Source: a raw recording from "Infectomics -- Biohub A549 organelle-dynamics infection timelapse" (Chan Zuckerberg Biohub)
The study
Live A549 human lung adenocarcinoma cells carrying fluorescent reporters are filmed on Mantis, a combined label-free and light-sheet microscope, to follow organelles during infection. With this marker there are 45 dengue fields (MOI 5, five wells) and 9 uninfected control fields (one well).

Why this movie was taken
It is one dengue field from that collection, not chosen for what it shows, and may be uneventful. Left panel: fluorescence, green = SEC61B (endoplasmic reticulum), magenta = pAL40 (viral infection reporter). From general knowledge, not the record, such sensors are anchored in the endoplasmic reticulum and move to the nucleus once cut by the viral protease. Right panel: label-free phase of the same field, one plane. 67 frames, 30 min apart, about 3 to 36 h after infection (start time taken from the archive's metadata); 0.227 µm per pixel. Fluorescence is a projection that may not span the cells' full depth, shown at gamma 0.7 with fixed contrast; the brightest parts can saturate. Bleaching, drift and focus are uncorrected. Fields of one well may overlap.

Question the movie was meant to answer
Over this period, what happens, if anything, to the endoplasmic reticulum, the reporter signal and cell shape, and when, in each cell?

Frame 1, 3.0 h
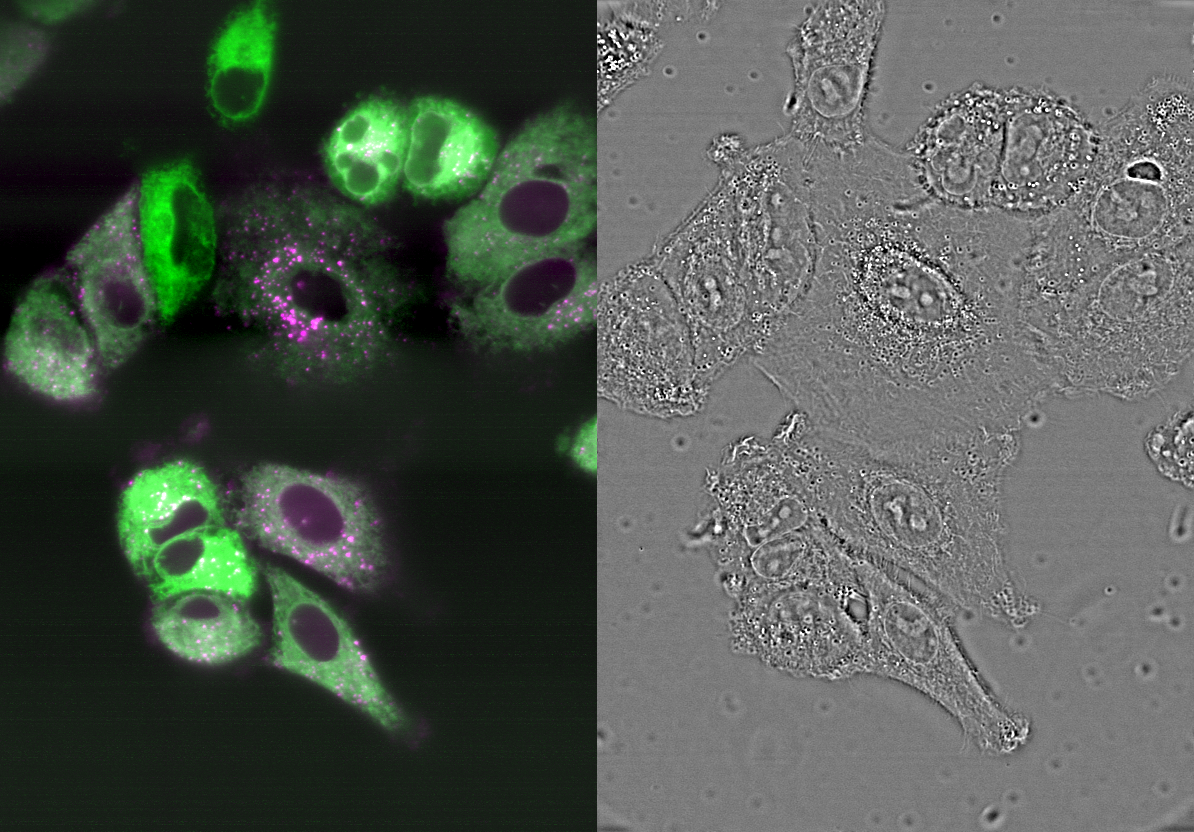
These A549 epithelial cells carry SEC61B, a tail-anchored subunit of the translocon, the channel through which new proteins enter the endoplasmic reticulum (ER), so it outlines the ER and the continuous nuclear envelope. Dengue depends on this organelle: its RNA is translated there into one polyprotein, the viral NS2B-NS3 protease helps cut it, and in other work the virus remodels ER membrane into replication compartments. If pAL40 works like similar sensors, that protease would free it from the ER to enter the nucleus, so rising nuclear signal would report viral translation and protease activity, not mere virus entry.

At 3 h, no cell shows strong nuclear reporter. Several nuclei, such as that of the spread cell below centre, hold a faint, even signal, probably baseline sensor or background, since little protease should exist this early. Reporter also sits in puncta, densest around the nucleus of the large flat central cell; these may be lysosomes or sensor aggregates, and are not evidence of infection. SEC61B level varies widely between cells, likely reflecting expression and cell thickness. The ER fills the cytoplasm and rims the nuclei, which are lobed or divided in one of the rounded paired cells. Phase shows nucleoli and mostly attached, spread cells, so each cell's own starting state is the baseline.

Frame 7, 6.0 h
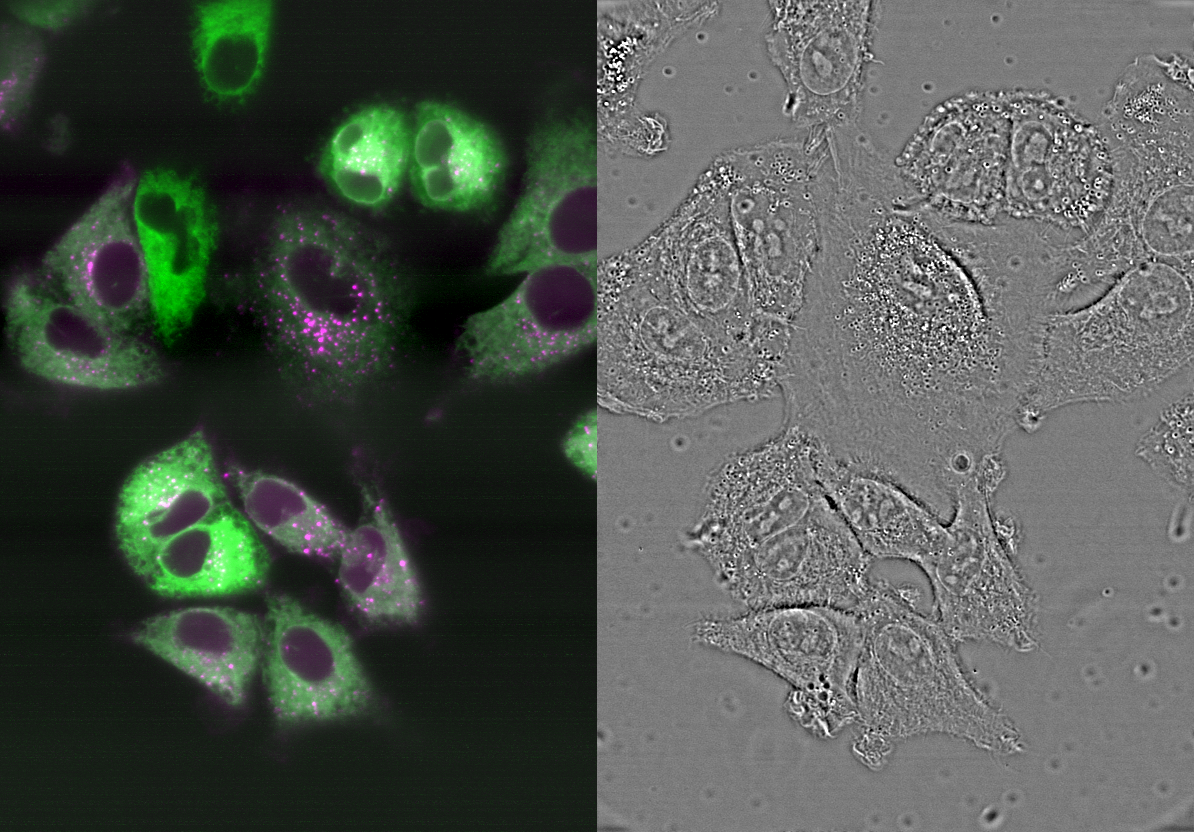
The spread cell below centre completes mitosis, so at least this cell is still cycling early in the infection window. It is flat at 4.0 h, rounded on radiating retraction fibres at 4.5 h and two separate cells at 5.0 h; by 6.0 h both daughters have re-spread. At 4.5 h its ER forms a ring around a dark centre, as expected when mitotic ER is excluded from the chromosome and spindle region. SEC61B then outlines a nucleus in each daughter, showing that ER and envelope are rebuilt. Both daughters inherit reporter puncta.

The faint nuclear reporter is not concentrated in that mitotic centre but returns in both daughter nuclei, probably a small soluble pool released at envelope breakdown and re-imported. It stays about as weak as in neighbouring nuclei, so it does not indicate protease activity. Elsewhere cells shift and reshape, and the right-hand pair draws apart, without clear ER reorganisation. Viral protease may still be too scarce to detect, or these cells may be uninfected.

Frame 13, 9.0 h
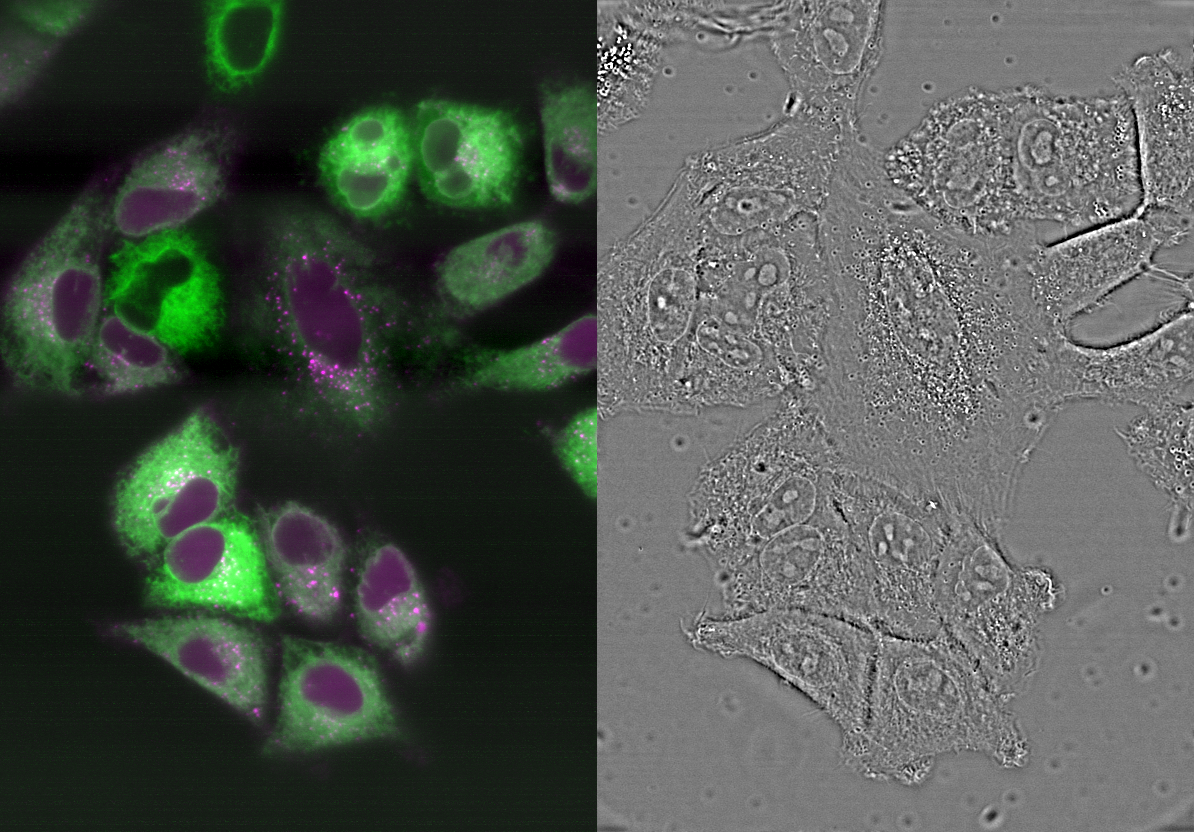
Viral protease activity probably starts to register now. From about 7.5 h nuclear reporter creeps up in several cells: in the lower cell of the bright lower pair it rises by about two thirds by 9.0 h, and the large flat central cell gains a modest, even signal while its puncta stay grouped at one nuclear pole. Nuclei in uninfected fields do not rise over these hours, so baseline sensor is a weaker explanation, and a similar dengue sensor begins to move at about 8 h in other work (PMC9640912). The bright SEC61B cells at left and top show no reporter even in their cytoplasm, so they probably lack the sensor and their dark nuclei say nothing about infection.

Cells keep dividing, so the cycle is not visibly blocked. In the left cluster, the cell beside the bright SEC61B cell rounds at 6.5 h and is two daughters by 7.0 h, re-spread by 9.0 h with ER and nuclear rims rebuilt. The lower right-hand cell contracts at 7.0 h and is probably two by 7.5 h; its upper neighbour probably divides between 8.5 and 9.0 h, though the field edge hides part of both. No clear ER remodelling appears.

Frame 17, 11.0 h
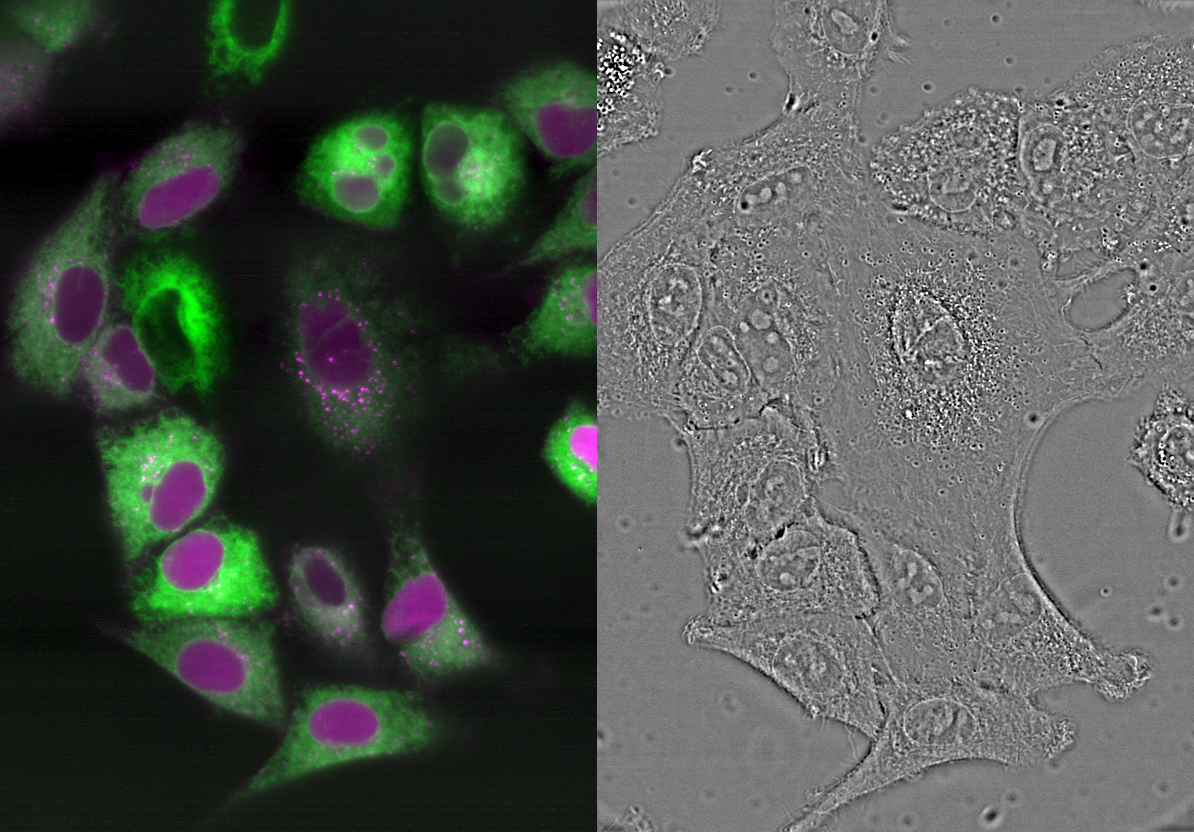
The lower cells build up nuclear reporter steadily, the pattern expected as dengue protease accumulates. In the rightmost cell of the lower group, nuclear signal more than doubles between 9.0 and 11.0 h while its cytoplasmic signal falls by about 30% and its puncta become less prominent, so sensor is moving into the nucleus rather than simply being made faster. Its dimmer neighbour does not change, so a field-wide focus shift is unlikely, and nuclei in uninfected fields stay dim, which argues against ordinary leakage. The large central cell brightens little.

At the right edge, a compact cell shows a very bright nucleus from 10.5 h, after rounding at 10.0 h. Its nucleus was outside the view before, so when cleavage began is unknown.

The ER stays continuous, with intact nuclear rims. In the central cell, SEC61B lines crossing the nucleus match creases in phase, probably folds of the envelope. The lowest cell stretches out a long tail, consistent with migration rather than injury.

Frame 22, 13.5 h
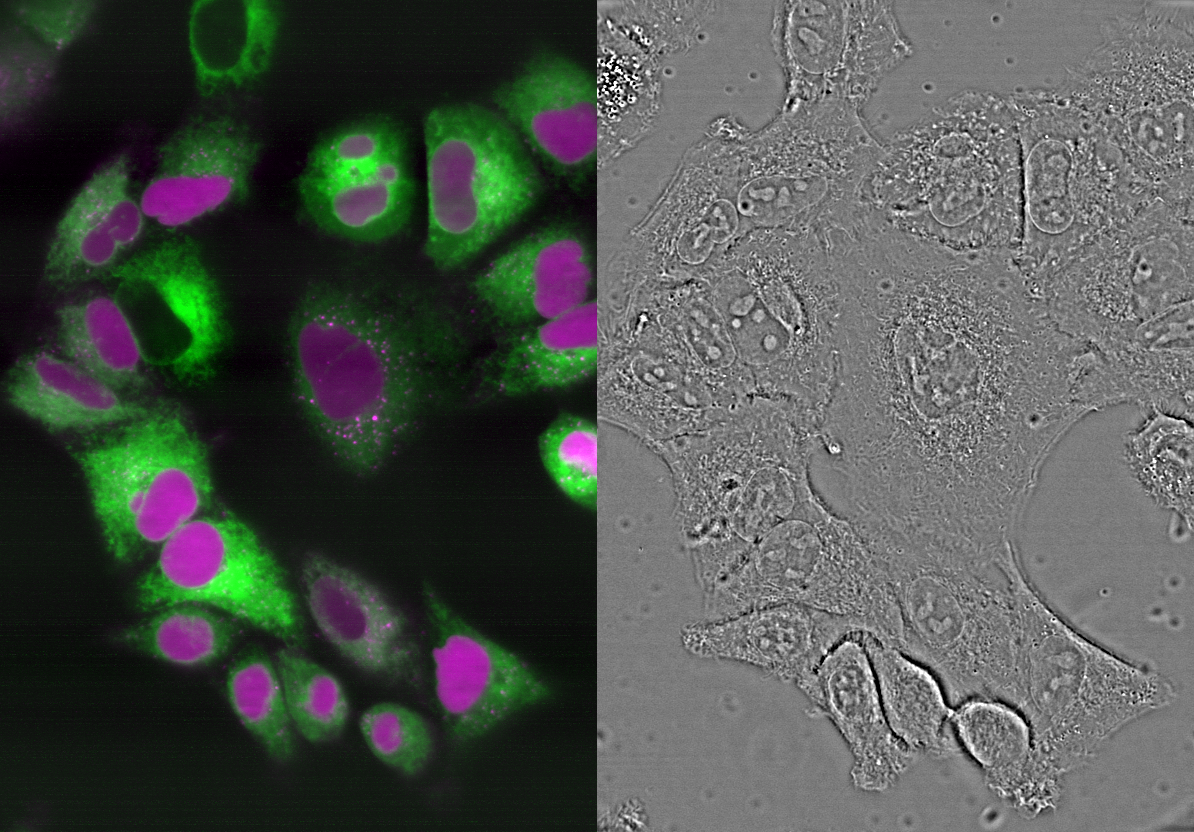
Most cells are now releasing sensor, and this does not stop them dividing. Nuclear reporter rises about another 45% in the non-dividing rightmost lower cell between 11.0 and 13.5 h, its nucleus becoming notched, while its cytoplasmic signal drops by more than half. The upper pair starts from about 11.5 h, the central cell gains by about half, and the dim lower neighbour only begins to rise from about 12.5 h. Onsets staggered by hours fit infections advancing at different speeds; protease activity is the likely cause, though unproven.

The large outer cell of the left cluster loses its even nuclear signal at 11.5 h, rounds at 12.0 h and is two cells by 12.5 h. The lower-left cell also rounds at 12.0 h and splits by 12.5 h; the lowest, tailed cell rounds at 13.0 h and splits by 13.5 h. In the lower-left cell, reporter spreads through the cytoplasm at mitosis, then concentrates again in both daughter nuclei within about an hour, which supports a soluble, re-imported pool; that alone is not fresh cleavage. Daughters rebuild their ER, and no clear infection-type ER remodelling appears.

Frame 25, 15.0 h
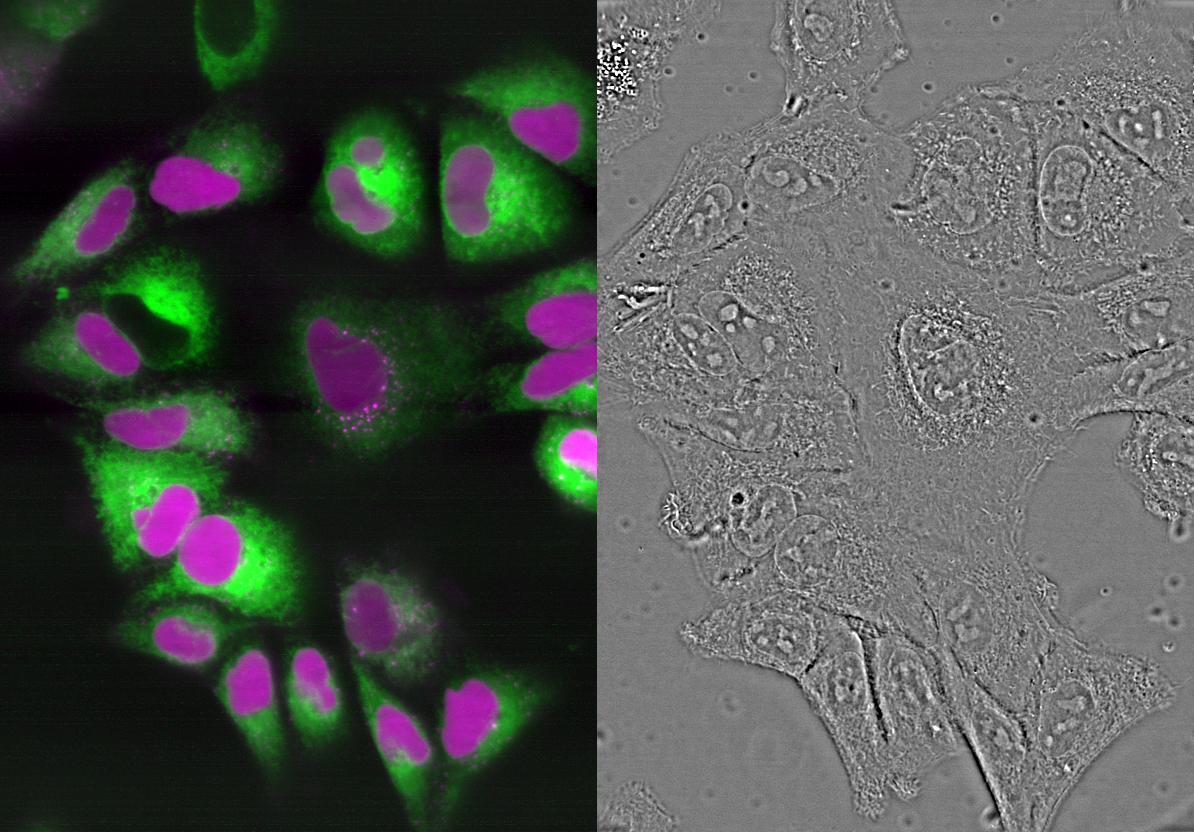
Reporter keeps entering the nuclei that lagged, while the earliest level off. Between 13.5 and 15.0 h the dim lower cell's nucleus gains about 65% and the large central and upper right cells about 35% each; the rightmost lower cell has reached a plateau, as expected once most of its sensor is cut. The central cell stays weaker than its neighbours, but its SEC61B is also faint, so a thin cell with little sensor explains the low signal as well as slow cleavage does.

The dividing cells return to interphase and no new mitosis is evident. The two daughters of the lowest cell flatten and lengthen, and their nuclei enlarge while retaining reporter. In the left cluster, the outer of the daughters born at 12.5 h slides below its neighbour and stretches out, showing normal motility.

ER begins to gather beside some nuclei. In the upper cell with the divided nucleus, dense SEC61B collects in the cleft between lobes as the larger lobe becomes deeply indented, and the lowest daughters hold small dense patches. This could be early viral ER clustering, though a misshapen nucleus and recent division can also crowd ER.

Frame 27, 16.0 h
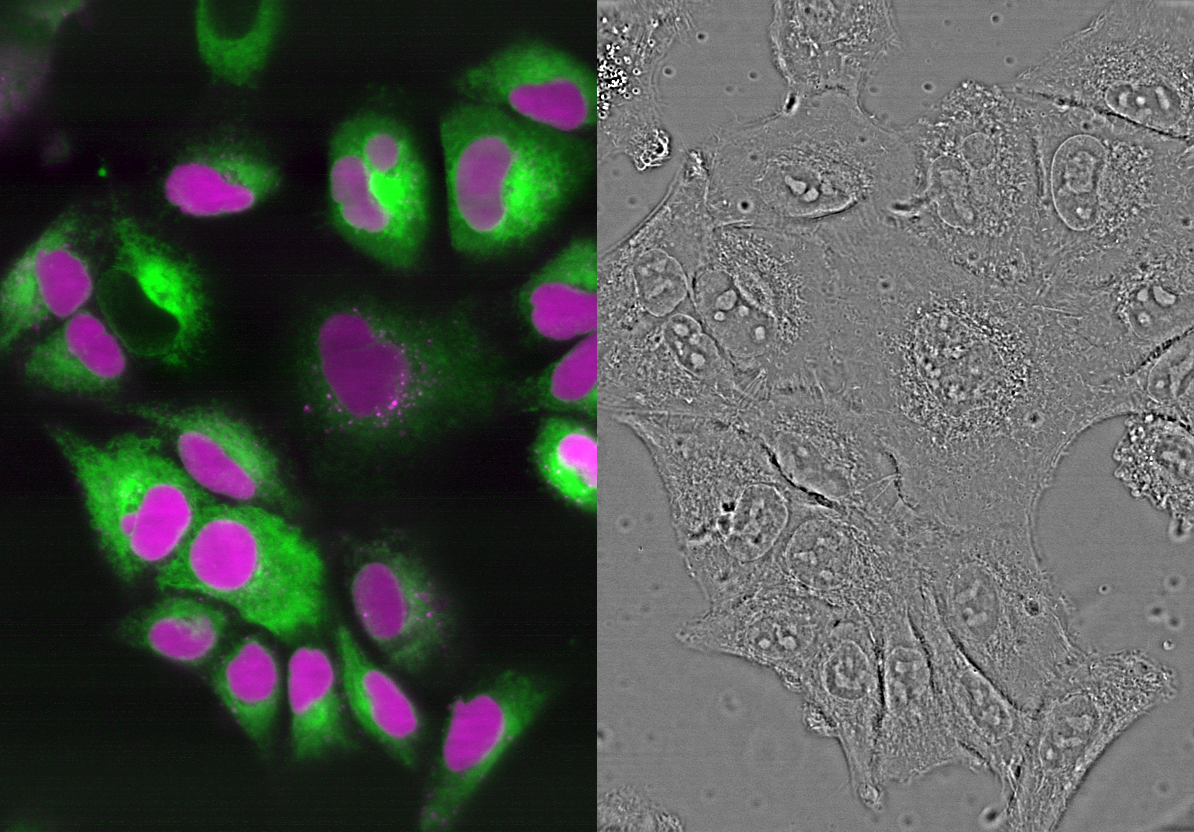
The dim lower cell joins its brighter neighbours: its nuclear reporter, rising since about 13 h, gains a further 40% by 16.0 h as its cytoplasmic signal falls by a third. Because it has not divided, import of newly released sensor, probably after protease cleavage, is likelier than mitotic redistribution. The large central cell's nucleus levels off near its highest value so far.

The compact right-edge cell becomes coarse and knobbly in phase, with a blebbed-looking margin by 16.0 h. Its reporter stays nuclear, which argues against mitosis. Early injury is possible, but uninfected cells in this experiment can carry knobbly margins for hours, so this is not a specific sign of infection.

In the round-nucleus cell of the bright lower pair, dense ER beside the nucleus spreads into an even network by 16.0 h as the cell extends. Such density can therefore reflect cell thickness or ER positioning rather than viral remodelling. The upper daughter of the cell that divided at 12.5 h migrates down into the left cluster, so motility continues with reporter in the nucleus.

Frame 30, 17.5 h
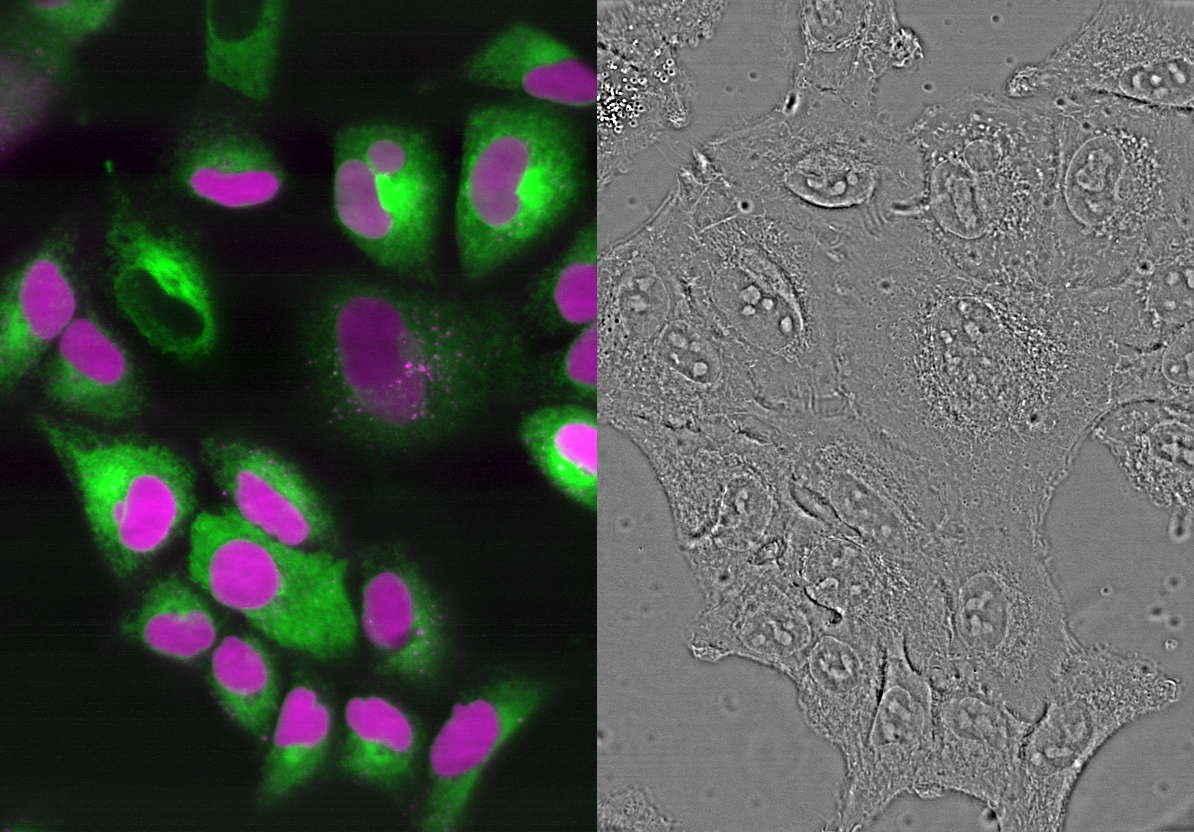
Dense ER beside an indented nucleus is now a shared change in this field. The upper right cell's nucleus deepens into a kidney shape around bright SEC61B, the upper-left cell's nucleus flattens into a crescent with ER along its concave side, and two lower daughters have notched nuclei with ER massed on one side. Uninfected cells here also show kidney-shaped nuclei facing looser ER, so the indentation alone is not viral, but dense ER patches have multiplied in this field while staying scarce in uninfected ones. In other work flaviviruses, dengue included, concentrate ER in perinuclear replication compartments, rising from about 16 h for Zika (PMC10754076). That makes viral clustering plausible; nothing here labels viral protein. The left cell without sensor resolves its dense ER patch into coarse strands as it lengthens, so ER positioning also changes by itself.

The dim lower cell gains about another 40% of nuclear reporter and nearly matches its bright neighbour. The central cell's nuclear signal dips slightly.

The compact right-edge cell loses most of its blebs and spreads from 17.0 h with its nucleus still bright, so its blebbing was reversible and not death.

